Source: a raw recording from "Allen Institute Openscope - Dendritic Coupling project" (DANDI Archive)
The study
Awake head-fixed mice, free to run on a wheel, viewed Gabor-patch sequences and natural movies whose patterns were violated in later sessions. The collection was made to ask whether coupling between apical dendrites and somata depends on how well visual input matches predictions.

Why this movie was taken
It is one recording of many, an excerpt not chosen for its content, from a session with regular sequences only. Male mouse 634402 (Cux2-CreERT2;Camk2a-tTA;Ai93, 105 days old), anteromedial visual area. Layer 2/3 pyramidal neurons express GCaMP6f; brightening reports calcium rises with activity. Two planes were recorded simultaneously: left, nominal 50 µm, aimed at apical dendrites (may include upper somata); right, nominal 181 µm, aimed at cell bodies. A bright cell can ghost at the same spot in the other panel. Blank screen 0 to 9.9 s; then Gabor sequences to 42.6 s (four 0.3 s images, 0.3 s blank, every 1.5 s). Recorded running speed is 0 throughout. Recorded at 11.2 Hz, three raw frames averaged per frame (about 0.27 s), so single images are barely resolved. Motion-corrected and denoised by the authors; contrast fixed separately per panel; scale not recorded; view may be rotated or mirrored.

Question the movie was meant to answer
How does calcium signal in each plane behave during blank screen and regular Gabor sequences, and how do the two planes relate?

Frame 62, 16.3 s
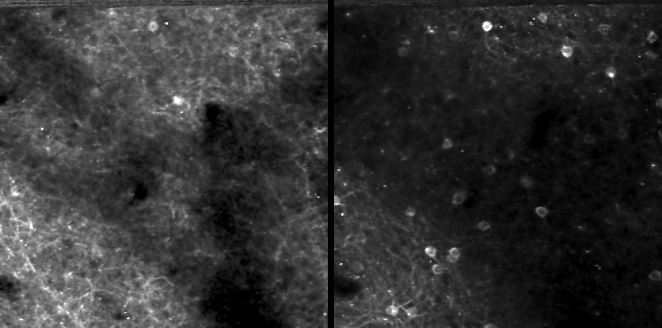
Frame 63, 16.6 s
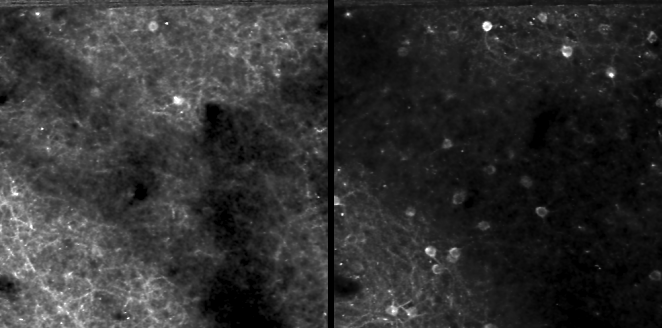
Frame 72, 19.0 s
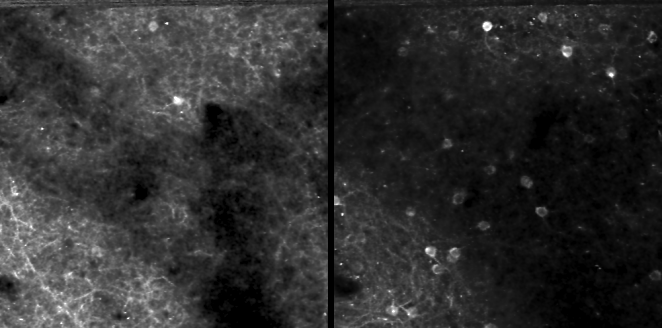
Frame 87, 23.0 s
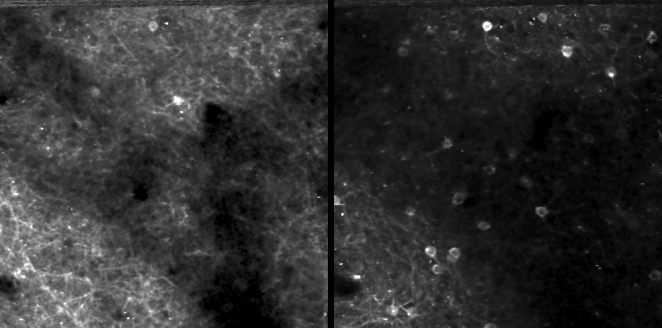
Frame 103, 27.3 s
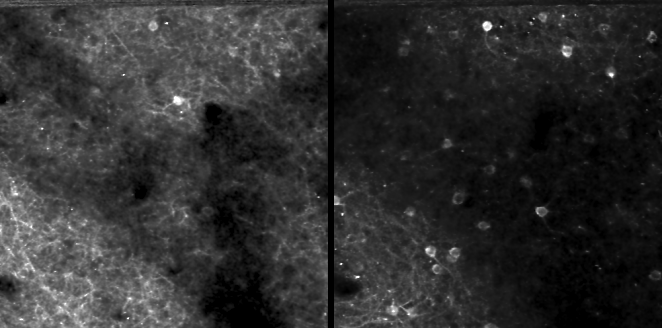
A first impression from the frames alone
Visible somatic events during the Gabor block bunch in the last part of the sequence. The notes repeatedly say that a rise began before an onset and therefore cannot be driven by it. Taken together, those times share a phase. The rises or peaks at 15.5, 18.5, 18.7, 29.2, 38.3 and 39.6 s lie about 1.1 to 1.4 s into a 1.5 s sequence, in different cells. The somata otherwise look sparse and unrelated. Inference: they could respond to the fourth image or to offset, or anticipate the next sequence, and onset-based viewing would miss this. Exceptions exist, such as the central soma's small peak at 27.3 s, and the events were picked by eye.

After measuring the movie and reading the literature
Late-sequence bunching of cell events: weak, unrepeated
In this one clip more calcium rises than expected start in the blank moment ending each picture sequence (14 of 36 where 7 were expected), but their peaks do not bunch, four other clips do not show it, and the same fraction appears before any sequence began.

Tests that could not be run come first: full-rate deconvolution, the full session and true stimulus timestamps. What follows rests on 22 sequences in one excerpt.

The first reader noticed that six calcium events in cell bodies fall late in the 1.5 s Gabor cycle. All six correspond to real brightenings. Four peak in the stated window; two only start there and peak later, one of them in the next sequence. At 0.27 s per frame, the window covers the fourth image, gray and next onset.

I then counted every large event. In 34 hand-placed somata, 18 active during the Gabors, half-rises fall 5, 7, 7, 3, 14 over images A, B, C, D and gray; peaks fall 10, 6, 8, 5, 7. A whole-cycle test finds nothing (p=0.48 and 0.88). A test of the gray slot alone does: 14 of 36 rises where 7.2 are expected (p=0.009), and 12 of 25 among larger events (p=0.002). Automatic regions agree (22 of 63, p=0.009). That slot was chosen after seeing the counts; allowing for the best of five slots gives 0.012 to 0.073. So the reader saw something in rise times, though not a response to the fourth image, which has the fewest hand-counted rises, and not a bunching of peaks.

Several results make a stimulus effect unlikely. About 8 of the 14 gray rises come from three shared moments. None of four other Gabor movies has the excess of rises (8/48, 7/38, 12/84, 18/76), including two from the same mouse. During the blank screen the same grid gives 6 of 18 in the gray slot, the same fraction as during Gabors, though 18 events are few. Event rate is unchanged.

Against this reading, the next-day movie has late peaks (29 of 48 in D plus gray, p=0.004). One dendritic tree contributes: 6 of 6 listed Gabor peaks share a phase. But its two blank-period rises fall at the same grid phase, so even this is not clear locking.

Averaging and denoising can shift an apparent rise between neighbouring slots, and a short excerpt can by itself produce a chance excess.

Nearest known is PMC10849505 (opened): gray-period and pre-sequence ramping activity in superficial V1, present before training. A new AM case would remain, but is not shown here. I judge chance clustering in one clip most likely (about 70%). Cause is untested: offset response and anticipation cannot be separated in regular sequences.

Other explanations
(a) Response to image D or its offset in some cells, about 20%. Against a D response: D holds the fewest hand half-rises (3 of 36). An offset response is compatible with gray rises. Lead: in rec_15984020 one dendritic tree has 6 of 6 listed Gabor peaks at phase 1.03-1.21 (p=0.0002, about 0.006 after 27 groups, post hoc). Against that lead: its two visible blank-period rises (1.9 and 8.0 s) also fall at about 1.1-1.2 on the grid, with no stimulus, so stimulus locking is unproved.

(b) Anticipation of the next sequence, about 7%. Gray rises fit, but it cannot be separated from offset here and is not repeated in 4 movies.

(c) Timing/denoising, about 3% as sole cause. Frame averaging and denoising may blur or advance a rise and move it between D, gray and A; constant offset leaves R unchanged (0.168) but changes slot counts.

(d) Motion, crosstalk, duplicates: no duplicate frames. Most named events are absent in the left panel, but (25,270) brightens in both panels at about 27.8 s, so sharing or crosstalk is possible for that one unlisted event.

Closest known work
Nearest: PMC10849505 (opened), L2/3 V1, ABCD sequence then 800 ms gray: cells active about 300 ms into gray and cells ramping to its end, present at baseline. Same: L2/3, sequence, gray-period activity. Differs: V1, 800 ms gray, trial-averaged. Left as new if real: the same in AM with Gabor sequences and 300 ms gray, which this clip does not establish.

PMC13496207 (opened): pre-stimulus ramps in L2/3 of PM and parietal cortex, also in naive mice, argued not predictive; audiovisual stimuli.

PMC12094227 (opened): spikes ramp between images in visual areas; task.

PMC10860604 (opened), PMC10192216 (opened): same A-B-C-D-G design in sister data.

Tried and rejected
Peaks versus half-rises; thresholds 8-30; hand and automatic ROIs; nulls rotating sequences or cell groups; other periods; timing shifts; plane means; slot tests and one vote per frame. My first conclusion of no departure from chance was too strong, because it rested on a whole-cycle test; the slot test shows a post hoc gray-slot excess of rises. Other results leaning to the claim: all-event hand half-rises >8 units p=0.104, period scan 0.05-0.06. In rec_15984020 the unmerged p=0.002 for half-rises became 0.17 after merging correlated ROIs, while peaks stayed at 0.025 by sequence. Power was simulated only for the whole-cycle test and independent events: 0.85 for 40% locking, 0.53 for 30%, 0.26 for 20%.

